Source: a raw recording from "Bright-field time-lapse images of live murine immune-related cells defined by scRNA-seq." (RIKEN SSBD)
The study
The depositors filmed single live mouse cells in bright field (Nikon Ti2-E, 20x objective), then isolated each with an automated cell picker and profiled it by single-cell RNA sequencing, which gave its type. One set covers three cell lines (T cell, leukemia, hematopoietic progenitor); the other covers primary peripheral blood mononuclear cells (CD4+ T, CD8+ T and B cells).

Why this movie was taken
It is one of many in the primary blood set, pairing live images with a sequencing-based identity. It shows one primary cell typed as CD8+ T. No treatment, stimulus or control is recorded; medium, temperature and substrate are unknown. Greyscale transmitted light, one focal plane, no reporter: brightness is optical contrast and depends on focus. 30 frames, 1 min apart, 0 to 29 min. The field is a 32 x 32 µm crop, enlarged 4x (bicubic) to 0.08 µm per pixel, with fixed contrast and no frames dropped or averaged. True sampling is 0.32 µm per pixel, so finer detail is not real. The crop appears re-centred on the cell each frame (inferred), so travel cannot be read from position. Any other cell in view is of unknown type.

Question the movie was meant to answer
What do the shape, outline and internal texture of a live CD8+ T cell look like over about half an hour, and do they change?

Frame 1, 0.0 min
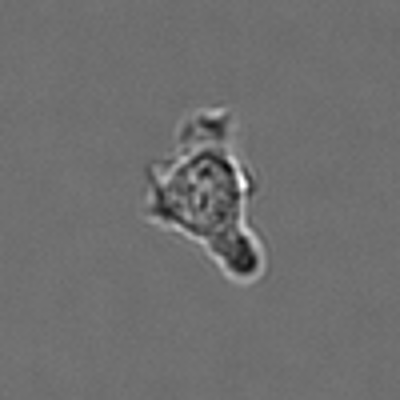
This is a single primary mouse CD8+ T cell, the lymphocyte that kills infected or tumour cells after it recognises peptide on MHC class I. Between encounters, such cells patrol. From other work, a motile T cell pushes out thin, actin-rich protrusions in front, carries its large nucleus in the body, and gathers myosin II, ERM proteins, the centrosome and many organelles toward a rear knob, the uropod, about 3-5 µm long and up to 3 µm wide [PMC2276041]. A resting cell is typically rounder: 95% of control human T cells were spherical without chemokine [PMC3619129]. With no stimulus recorded, the movie asks whether shape, outline and texture hold steady or keep being remodelled over half an hour.

At the start this cell is clearly polarised, not round. Its body is about 6 to 7 µm across, mottled inside, and probably filled mostly by the nucleus, with chromatin and a thin cytoplasmic rim giving the texture. From one end a thick, smooth knob about 3 µm wide extends through a broad neck, which fits a uropod. Away from it, the body bears thin, irregular, faint flaps and a pointed corner, probably lamellipodia or ruffles partly out of focus. A bleb or adherent debris could mimic either structure. The smooth, continuous outline suggests an intact membrane. Front and rear are guesses from a single frame; movement away from the knob, and turnover of the flaps, would support an actively crawling cell.

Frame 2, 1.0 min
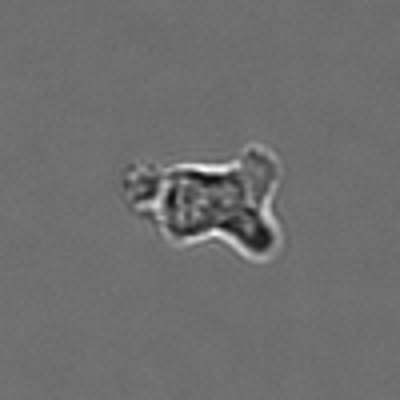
The T cell is crawling and rapidly remodelling its cortex: within a minute the rounded-triangular body has become a blockier, drawn-out one with straighter sides, and its surface projections have been redistributed. The separate flaps are no longer recognisable. A compact, irregular tuft now sits at one end of the body, while a new smooth lobe about 3 µm wide has emerged at the other, beside the persistent dark knob. Simple rotation is unlikely to explain this, because the knob swung only modestly.

Although each frame is re-centred, the faint background slides rigidly past the cell and shows that it moved about 7 µm in this minute, almost directly away from the knob. The knob therefore trails, as a uropod should, and the tuft lies on the leading side, where ruffling actin is expected.

The pale, untextured lobe is probably thin, organelle-poor cytoplasm, pushed out by actin polymerisation or as a pressure-driven bleb where the cortex weakened; one-minute sampling cannot separate these. It points well off the direction of travel, so it is a side protrusion rather than the front. The body's new shape suggests actomyosin squeezing it and the nucleus, though a change in viewing angle could contribute. Such fast turnover fits active remodelling rather than stuck debris.

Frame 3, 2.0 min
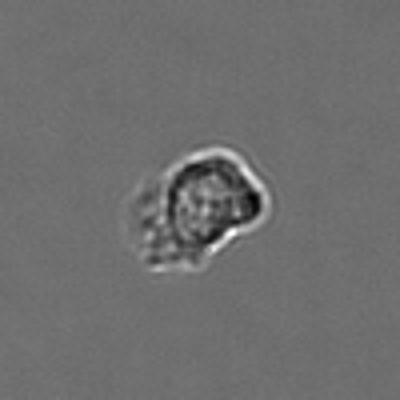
The T cell crawls on with its fringe leading while it pulls in its trailing side, going from a drawn-out block to a compact, rounded body within a minute. Against the background it moves another 4-5 µm, with the dark knob still behind. The pale lobe beside the knob is gone and the knob has shortened to a blunt, dark tip, probably because actomyosin contraction drew that cytoplasm back into the body. A lobe that comes and goes in about two minutes fits a bleb regaining its cortex or a failed pseudopod, though the cell could also have rolled it out of view.

At the leading end, the tuft has widened into a thin, uneven fringe about 3 µm deep that wraps that side of the body. This is probably an actin-driven, ruffling lamella, partly out of focus. Its growth as the cell advances fits fringe as front and blunt tip as a contracting uropod. The mottled interior has also rounded up, which suggests that the nucleus is less squeezed.

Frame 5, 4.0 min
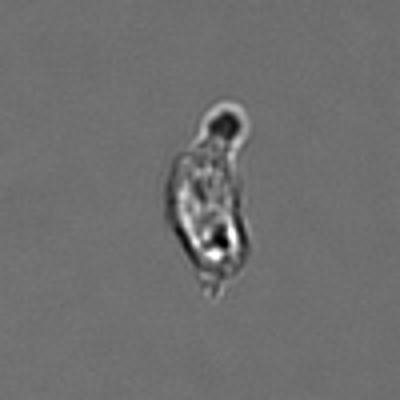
The T cell keeps its polarity while it stretches and steers round a curve. Within a minute of rounding up it lengthens to about 13 µm with a shallow waist and two textured lobes, then reaches about 16 µm, with a narrow neck leading to a compact, dark knob. Actomyosin contraction around the sides could squeeze the cytoplasm and deformable nucleus into this form while the opposite end extends.

The background shows two steps of about 6 and 4 µm along a bending path, whose heading turns by about 60°. The knob-to-fringe axis swings by about 65° in the same sense, with the knob trailing, so the turn is crawling with a persistent uropod rather than passive tumbling; the blunting at 2 min was a brief shortening rather than loss. The broad fringe has dwindled to a tuft about 2 µm long, so the front has retracted its lamella or turned it out of view.

The body's edge contrast has reversed while the knob's has not, suggesting a tilted cell with its ends at different heights. The strong dark-and-bright spot near the tuft could therefore be a granule or vesicle, or only a focus effect.

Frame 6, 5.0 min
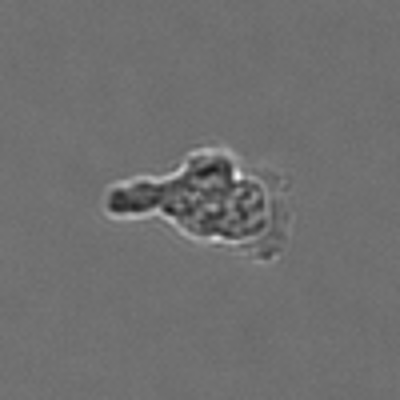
The T cell makes a fast dash and turns within a minute, moving about 18 µm against the background, more than its own length. Its long axis swings by nearly a right angle, yet the knob stays behind and the fringe ahead. A cell merely pivoting on a small contact would not travel like this, so it is probably steering its front while the uropod is dragged round after it. Such a step is near the 20 µm/min peak reported for T cells in collagen [PMC2276041].

The uropod has changed from a compact knob into a dark stalk about 4 µm long and 2.5 µm wide, perhaps stretched as the cell pulls away from an adhesion at its tip, or simply now seen side-on. Opposite it, the tuft has spread again into a faint fringe about 2 µm deep with a denser corner, as expected if the lamella cycles between spreading and retracting.

The body is shorter and broader, with a shoulder set off by a sharp notch, probably uneven cortical contraction or a bulge. Its outline now matches the stalk's in contrast, so the cell probably lies flatter. Because the strong spot vanished too, a focus effect now explains it better than a granule.

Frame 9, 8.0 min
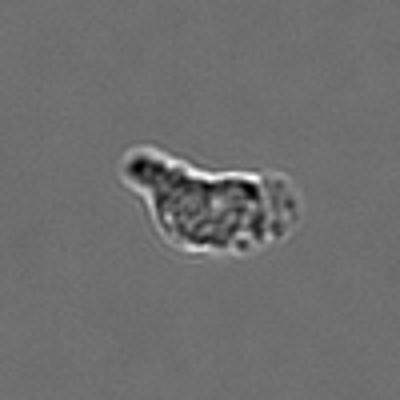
The T cell crawls on a nearly straight course while it reshapes both ends, and its rear knob proves less permanent than its direction. First the stalk shortens while the leading fringe collapses into a few finger-like spikes about 2.5 µm long, probably bundled actin, retraction fibres or ruffles seen edge-on. A minute later the cell is pear-shaped: the trailing end is broad and smooth with no knob, and the leading end narrows into a bent, ragged lobe. By 8 min a dark knob again trails behind a fringed front, and the cell spans about 14 µm.

The background shows steps of about 4, 5 and 10 µm within about 15° of one heading. The bent lobe lies on the leading side, so it is not the knob swung round; actomyosin contraction more probably drew the uropod into the body before it re-formed at the same end, although it could also have tipped out of view. The rear can thus keep its place while its shape is lost.

The front has meanwhile spread into a rounded lamella about 3 µm deep, more clearly bounded than before, as the cell speeds up. Its dark spots could be ruffles or small organelles entering from the body; bright field cannot decide.

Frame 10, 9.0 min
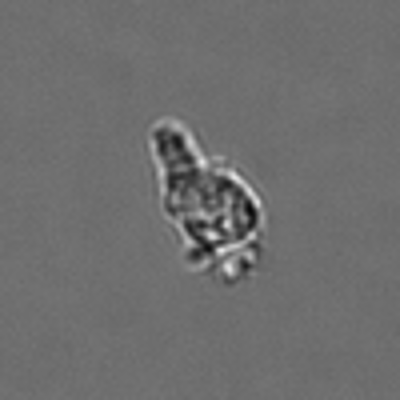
The T cell crawls quickly and keeps its polarity through another turn while its front gathers up. It moves about 13 µm in the minute with the stalk trailing, and its axis swings by roughly 35-45°, yet stalk and lamella stay opposite each other and overall length holds near 14 µm. A small dark bump beside the lamella's base also lies where such a turn would carry it, which favours the whole cell steering round over newly built ends.

The rounded lamella has broken into coarse lobes: that bump, now standing out from the body, and a stronger-contrast cluster about 3 µm across. Its thin actin sheet has probably lost adhesion and folded back into ruffles, although blebs or a tilted, defocused sheet could look similar.

The uropod is now a straighter, thicker stalk, about 4 µm long, and its single dark tip has become two dark bands. Cytoplasm and organelles may have moved into it, but focus could produce the same pattern.

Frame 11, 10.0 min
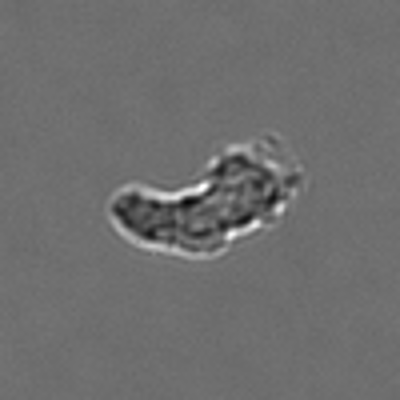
The T cell bends as it crawls, changing from a stalked body into a smooth bean, which suggests that cytoplasm, and perhaps part of the deformable nucleus, is being redistributed along its length. The neck is gone: the former stalk has broadened from about 3 to 4.5 µm, while the body has slimmed from about 7 to 5-6 µm and overall length has risen only slightly, to roughly 15-16 µm. Stronger actomyosin contraction along the concave flank could bend the cell, though adhesion at one end or a tilt could also do so.

The axis has swung back by 60-70°, with smooth and fringed ends still opposite. The coarse lobes have given way to thin, broken flaps, fitting continued ruffle turnover. A shallow crescent about 1 µm deep along the convex flank is probably a low bleb or thin lamella.

The cell has moved about 9-10 µm, and the broad, filled arm is still the trailing end. It is therefore better read as a uropod swollen with cytoplasm than as an advancing pseudopod. The fringed front already points away from the line of the last step, so the bend probably marks the start of a turn.

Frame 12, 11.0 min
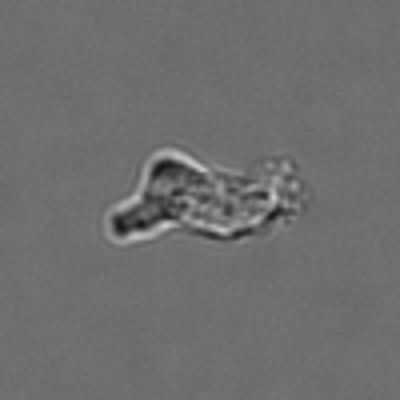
The T cell has turned and dashed ahead, narrowing its broad arm back into a stalk and raising a smooth bulge beside it. It moves about 15 µm, toward where its front already pointed when it was bent, with its heading changed by nearly 70°. The arm drops from about 4.5 to 2.5-3 µm wide over its last 4 µm, while the flank that was concave now swells out next to it. Actomyosin constriction could have squeezed cytoplasm from the trailing arm into the shoulder, perhaps where the cortex was weaker. A large bleb, a shifted nucleus or a roll of the bent cell about its long axis are alternatives.

The long axis barely turned and length stays near 16 µm, so pivoting in the plane cannot explain the change in outline. The stalk's return at the trailing end fits a uropod that repeatedly widens and constricts as the cell advances.

At the leading end, the flaps have gathered into a speckled tuft about 3 µm deep, probably ruffles or small blebs. The body's lower edge has reversed contrast but the stalk's has not, so the ends probably sit at different heights and the coarser interior texture may be partly focus.

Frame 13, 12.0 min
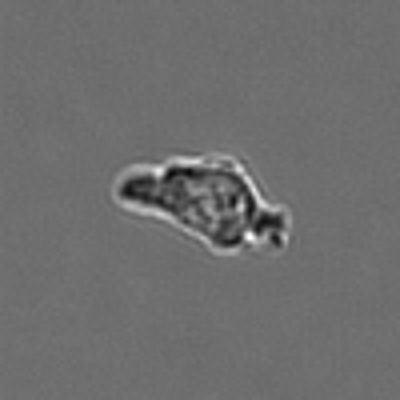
The T cell crawls another 13 µm as it shortens and gathers its bulk into a broad, wedge-shaped body, probably because contraction along its length and recoil of the deformable nucleus draw its contents together. The body goes from about 10 by 5 µm to 7-8 by 6 µm, and is now widest toward the front. The shoulder beside the stalk has flattened to a small step, so cytoplasm or the nucleus has probably shifted forward, though a roll of the cell could contribute.

The stalk persists at the rear, shorter and more tapered. Ahead of the body, the speckled tuft has condensed into a dark, forked knot about 2.5 µm across on a short neck, probably ruffles or small blebs drawn together.

The rim contrast is now nearly uniform, suggesting the cell lies flatter, so focus may have exaggerated the tuft's change. The mottling persists, so focus alone did not create it at 11 min. Both ends carry dense appendages and look alike, but movement separates them: the forked knot leads and the stalk trails.

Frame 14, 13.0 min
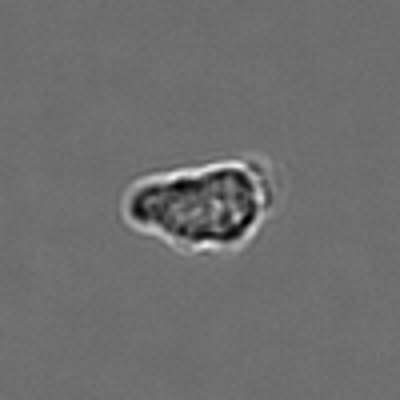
The T cell slows and draws in both appendages, becoming a compact pear that shortens from about 14 to 11-12 µm in a minute. Its step falls from about 13 to 7 µm, still with the narrow end behind. The stalk's step has smoothed into a continuous taper about 3 µm wide at its tip. Actomyosin contraction along the cell probably pulled the stalk's cytoplasm into the body, although tilt could shorten its outline too.

At the broad leading end, the dark forked knot has gone, and a faint crescent only about 1-1.5 µm deep now lies against the body. Its ruffles or blebs probably retracted or unfolded into a thin lamella, but they could also have tucked beneath the cell. Either way, little front is spread, which may be why the cell covered less ground.

The axis turns by less than 40°, so in-plane pivoting cannot explain the shortening. The mottling persists, giving no sign that the interior lost its organisation as the outline changed.

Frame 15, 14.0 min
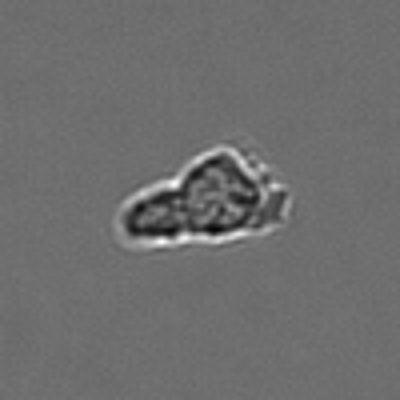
The T cell stretches again from about 11-12 to 13-14 µm, dividing into a rounded body and a rear lobe while it rebuilds a thin protrusion in front. It advances about 7 µm, directly away from the lobe. The smooth taper has become a sharp notch on one flank, setting off a blunt, textured lobe about 4.5 µm long and 3.5-4 µm wide. A local actomyosin constriction probably pinches here, with organelle-bearing cytoplasm in the uropod and most of the nucleus in the 6-7 µm body. A faint dark boundary at the neck fits this, but part of the nucleus could extend into the lobe.

At the leading end, the faint crescent has given way to a pale, nearly textureless flap about 2.5 by 3 µm, with small beads along the neighbouring edge. Its angular outline, and its place in the direction of travel, favour an organelle-poor actin lamella over a rounded bleb, although a tucked sheet could have unfolded. The axis barely turns, so this is mainly reshaping, perhaps with some roll.

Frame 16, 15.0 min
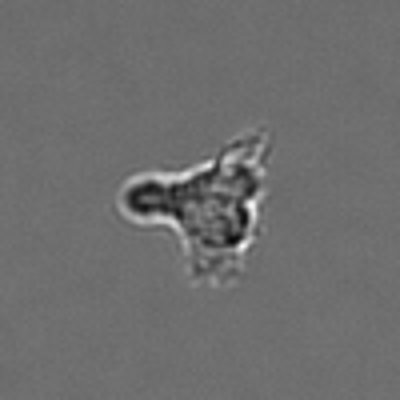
The T cell appears to split its front, replacing the single end flap with two thin protrusions on either side of its broad end. One is a pointed, dark-edged flap about 4 µm long, probably a folded lamella or one seen edge-on; the other is a ragged fringe about 3 µm deep and 4-5 µm wide. Between them the leading edge is indented and almost bare, although the cell has still moved about 8 µm straight ahead. In neutrophil-like cells, split fronts compete and one eventually retracts [PMC10150694]; here the two point roughly 60° and 75° to either side of the path. Splayed retraction fibres, or one sheet folded beneath the cell, could look similar.

The rear lobe has tightened from about 3.5-4 to 2.5-3 µm into a smooth, dark stalk, while the body has broadened across the axis. Actomyosin constriction probably pushed cytoplasm forward, again fitting a contractile uropod. The stalk's texture has faded to a pale core between dark sides, so organelles may have left, though a narrow cylinder's optics could produce this. The indentation and faint dark band crossing the mottled body may mark a fold in the nucleus or cortex.

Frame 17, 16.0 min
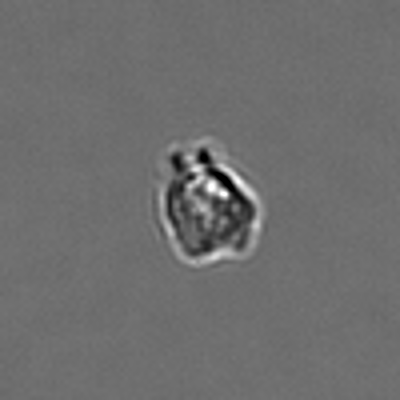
The T cell stalls and collapses its stalk and both thin protrusions into a compact, nearly round body about 7.5 µm across, its shortest form so far. Against the background it shifts only about 2 µm in the minute, after 8 µm the minute before, so losing its shape and losing its motion coincide. Contraction of the cortex with loss of adhesion could pull in these extensions within a minute, as the cytoplasm and probably the nucleus recoil toward a sphere. In other work, spontaneous pauses of crawling T cells coincide with calcium signals [PMC5747518], but nothing here reports calcium. A stalk tipped along the viewing axis is an alternative for the shape alone.

Two dark pegs, each about 1 µm wide and 1.5 µm long, remain at one end, with a faint pale border around them. They could be the two competing protrusions drawn together, a folded sheet seen edge-on, or small blebs. With so little travel, movement does not tell front from rear here.

Two bright spots beneath the pegs may be vesicles or granules, or light focused by a steeper or tilted surface. The mottling and continuous outline persist, giving no sign of rupture.

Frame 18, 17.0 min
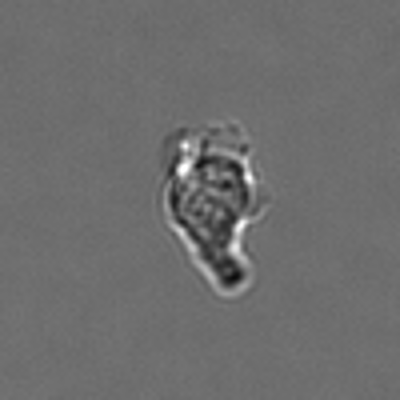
The T cell re-polarises and sets off in a new direction within a minute of rounding up, stretching from about 9 to 14 µm with a broad fringed end and a tapered, dark-tipped stalk opposite. It moves about 7 µm with the fringe leading, on a heading about 95° from its course before the stall, so the pause served as a sharp turn. The stalk points about 110° away from where it did at 15 min; either the whole cell swung round or its ends were rebuilt in a new place. Actin polymerisation has probably spread the thin sheet while actomyosin squeezed cytoplasm into the stalk, which is about 2.5-3 µm wide at its tip.

A pale, speckled fringe about 2.5-3 µm deep now spans the end that carried the two pegs, so they were most simply parts of a folded or retracted lamella. The new heading lies on the side of the pointed flap at 15 min rather than the ragged fringe, as if the flap's side had won.

The bright spots now lie along the margin and within the fringe, favouring light bent by steep or folded edges over internal granules. A faint, curved process about 2 µm long beside the neck is probably a retraction fibre or the edge of a thin flap. Mottling extends into the taper, so the nucleus may be deforming there, although organelles could look alike.

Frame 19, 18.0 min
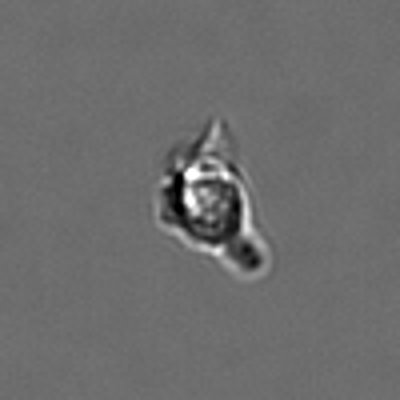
The T cell crawls about 13-14 µm along its new course while it pulls its broad front into two separate protrusions and its contents withdraw from the rear taper, so the ends keep their roles but the middle is repacked. The speckled sheet is replaced by a pointed, almost textureless spike about 3 µm long, pointing the way the cell moved, and a dark, angular flap up to 2 µm deep along one flank. A lamella losing adhesion except at one point could be drawn into such a spike, although actin may also have pushed it out. The flap is probably folded lamella or ruffles, though blebs remain possible.

The smooth taper becomes a stepped neck, and the mottled region rounds up to about 4-5 µm. The nucleus has probably recoiled out of the taper, leaving a stalk with two dark spots that could be organelles. The paired bright and dark bands beside the flap suggest a steep or tilted surface, so focus may exaggerate this compaction. The stalk trails opposite the spike as the axis turns only about 20°, so polarity continues.

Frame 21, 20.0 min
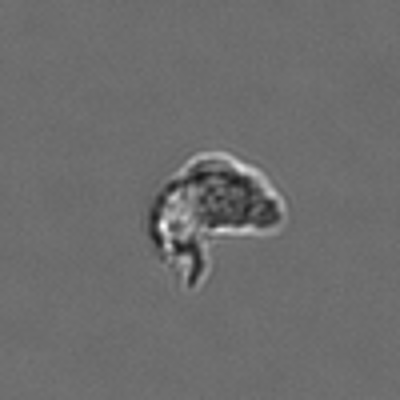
The T cell makes a U-turn: it crawls about 13 µm with its stalk trailing, then reverses its heading by about 150° and moves a similar distance back toward where it was at 18 min. By 19 min the spike and dark flap have given way to faint, ragged fringes about 2.5 µm deep at the front and along one flank, opposite a thicker stalk. A minute later the cell is bent into a hook, as expected if the front has already turned while the rear still points the old way.

The stalk's side now holds a blunt, textured lobe that merges with the body. Actomyosin relaxing at the neck probably let cytoplasm, perhaps with part of the nucleus, move back into it, so the nuclear recoil I suggested at 18 min was brief at most.

The other arm of the hook bends into a pale zone ending in a curved process about 3 µm long and 1 µm wide. This lies within about 30° of the new heading, so it is probably a leading, folded lamella rather than a retraction fibre. Uneven cortical contraction or adhesion at its tip could bend the cell. Opposite rim contrast at the two ends suggests tilt, so focus may account for the pale zone and the finer mottling.

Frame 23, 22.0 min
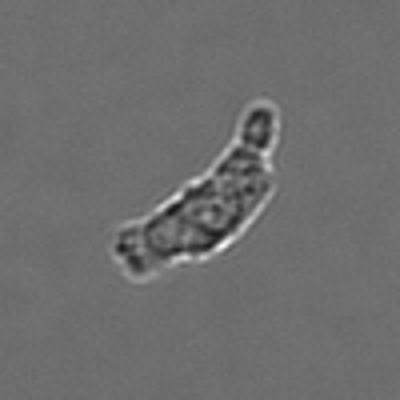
The T cell completes its turn and runs, unbending from its hook and then stretching to its longest so far. It moves about 18 and then 16 µm in successive minutes, among its fastest steps. By 21 min the curved process has given way to a ragged, leading broad end about 7-8 µm across, as if a folded lamella had opened. Behind it, the textured lobe has probably narrowed into the smooth, tapered stalk, swinging by about a right angle, which fits a uropod following the front round the turn.

A minute later the body has slimmed to about 5 µm and the cell spans 16-17 µm. Circumferential actomyosin contraction could squeeze cytoplasm and nucleus lengthwise, although a front pulling against an adherent rear could stretch it too. The uropod becomes a pinched knob about 2 by 3.5 µm, while the front is a pale cap with two dark spots, perhaps ruffles.

A dark curved boundary separates cap from body and may mark the elongated nucleus's edge; lines across the body could be nuclear folds. The more uniform rim suggests the cell lies flatter, so focus probably exaggerated the coarse texture at 21 min.

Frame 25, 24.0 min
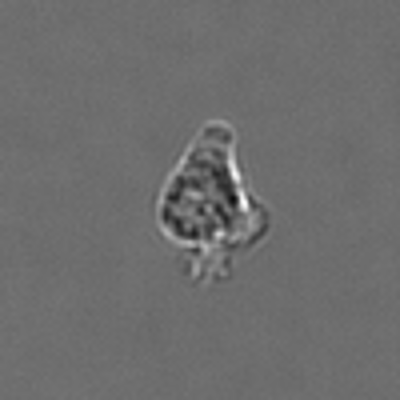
The T cell folds up from its longest form and reopens its front, probably as actomyosin shortens it while actin spreads new membrane at the leading end. It covers about 15 and then 9 µm, so it slows as it shortens. By 23 min the slim body has thickened into a wedge up to 8 µm wide with a dark-edged, rounded interior, fitting a nucleus recoiling from its stretched form. The small cap has given way to a nearly textureless, pleated fringe about 4 µm deep, while the trailing knob persists on a thick neck.

A minute later the knob and neck smooth into a blunt taper, still at the rear, perhaps as cytoplasm drains forward, and the body measures about 10 by 7 µm. The fringe is now two protrusions: a ragged tuft about 3 µm long in the direction of travel and a rounded flap on the neighbouring flank. They may be competing fronts, as suggested at 15 min, though tearing of one sheet's adhesion or a bleb could look similar. The arcs across the taper may be cortical folds or a focus effect, since uneven rim contrast suggests tilt.

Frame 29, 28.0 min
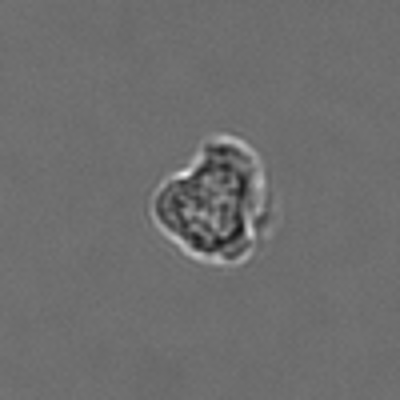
The T cell rebuilds its polarised form and crawls on, then turns, stalls and loses that form as it contracts. By 25 min the blunt taper has pinched back into a dark knob on a neck, so the loss at 24 min was brief. A deep bite about 1.5 µm wide in the flank is probably a gap between the filling flap and the body, or a fold; it is gone by 26 min. The trailing stalk then holds two dark beads, perhaps organelles, opposite a bent spike and a pale flap. The cell has moved about 9 and 13 µm in these two minutes.

At 27 min the axis has swung by nearly a right angle and the heading by about 75°, with a step of only 5 µm. The knob still faces a forked tuft, which lies in the new direction, so the polarised cell steers rather than tumbles.

By 28 min the cell is a three-lobed body about 10 µm long, without stalk or tuft, and has moved only about 2 µm. This repeats the pairing of rounding with a stall seen at 16 min. Actomyosin contraction with adhesion loss probably drew the ends in, though tipping could hide the stalk. A smooth crescent along one flank may be new lamella or a low bleb beside the mottled, probably nuclear region; front and rear are unclear.

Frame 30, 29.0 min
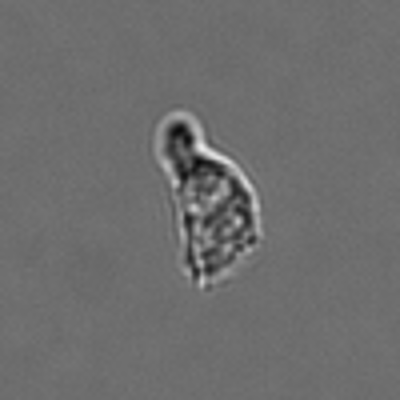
The T cell re-polarises and moves off again within a minute of contracting, lengthening from about 10 to 13-14 µm and rebuilding a dark, smooth stalk about 4 µm long and 2-2.5 µm wide. It travels about 10 µm, almost directly away from this stalk. Actomyosin constriction probably squeezed cytoplasm into this uropod, although a stalk tipping back into view would look similar. Which of the three lobes became the stalk cannot be traced.

At the leading side, the body ends in an oblique, beaded edge with only a thin, pale border, probably a lamella starting to spread or small ruffles. The smooth crescent is gone, so it was short-lived. A straight dark seam along one flank, ending in a small point, may be folded cortex or a sheet seen edge-on. Diagonal bands across the mottled body could be nuclear folds, organelles or focus effects.

Over the half hour, the cell's outline changes every minute, while a stalk-and-fringe form repeatedly returns. The mottling persists but rearranges, and the outline stays continuous, fitting a live, actively remodelling cell. The background record shows that it also migrated, by about 280 µm of winding path and 120 µm net, with the stalk behind in nearly every frame where it can be seen.

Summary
In motile T cells generally, actin polymerisation spreads a thin front, while actomyosin contraction shapes a rear uropod and squeezes the deformable nucleus. This CD8+ T cell probably uses the same machinery, though no molecule is labelled. It is an actively crawling cell: the frames are re-centred, but the faint background slides rigidly past it and records its travel. It covers about 280 µm of path in 29 min, averaging near 10 µm/min (2 to 18 µm/min) and ending about 120 µm away. The dark stalk trails within 45° of the rear in 24 of the 26 frames where a stalk or knob and the preceding step can be compared, so it behaves as a uropod and the fringed end as the front. It starts polarised (0 min), rounds up by 2 min, stretches to about 16 µm (4 min) and dashes about 18 µm while turning (5 min). The knob disappears and returns at the same end by 8 min. The cell bends into a bean before a turn (10-11 min), slows as a pear (13 min) and splits its front (15 min). It then rounds up and nearly stalls (16 min) and leaves on a course about 95° away (17 min). It makes a U-turn as a hook (19-20 min), runs at its longest, 16-17 µm (21-22 min), stalls again as a three-lobed body (28 min), and moves off with a stalk at 29 min. Tilt or rolling could contribute to many of the shape changes.

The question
The movie answers the question for this cell. The outline clearly changes every minute: compare the stalked, flapped cell at 0 min, the compact pear at 13 min, the spiked cell at 18 min and the stalked wedge at 29 min. The recurring shape is a mottled body with a smooth dark stalk behind and a thin, changeable fringe in front (0, 8, 17 and 29 min). The outline stays continuous, with no sign of rupture. The mottling persists but rearranges, and one focal plane cannot separate moving contents from tilt or focus. The nucleus and the molecular identity of the ends remain unconfirmed. One cell cannot show what is typical: two other CD8+ cells from the set are mostly round, and a third is blebbed or rounded with no sustained stalk. Round cells in some other fields drift steadily by about 8-10 µm/min, so a small part of the net travel here could be drift, but a steady drift cannot turn with the cell's own axis.

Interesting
1. Shape and movement are coupled. The two nearly round frames (16 and 28 min) are the two stalls, with steps of about 2 µm, and longer outlines tend to follow longer steps. I am fairly sure of this in one cell. Pauses in crawling T cells coincide with calcium signals elsewhere [PMC5747518]; a calcium reporter with tracking would test that here.

2. The cell turns in two ways: by steering with its stalk trailing (4-5 and 27 min) and by rounding, then setting off in a new direction (16-17 min). I am fairly sure of the headings, but unsure whether rounding rebuilds the ends or swings the whole cell. Imaging labelled ERM proteins, centrosome and actin in 3D every few seconds, with and without ROCK inhibition, would decide.

3. The mottled region lengthens as the cell stretches (22 min) and shortens as it contracts (24 min), suggesting repeated nuclear deformation, which matters for squeezing through tissue. My confidence is low to moderate, because organelles and focus could mimic it. A live DNA dye with volumetric imaging would decide.

4. The cell is polarised and migrating from the first minute with no recorded stimulus, at a speed like the 10 µm/min or more reported in lymph nodes [PMC4865483]. It could be antigen-experienced, responding to serum or handling, or spontaneously motile. Its own RNA profile could be checked for naive, memory and activation genes, then compared with shape and speed across the set.

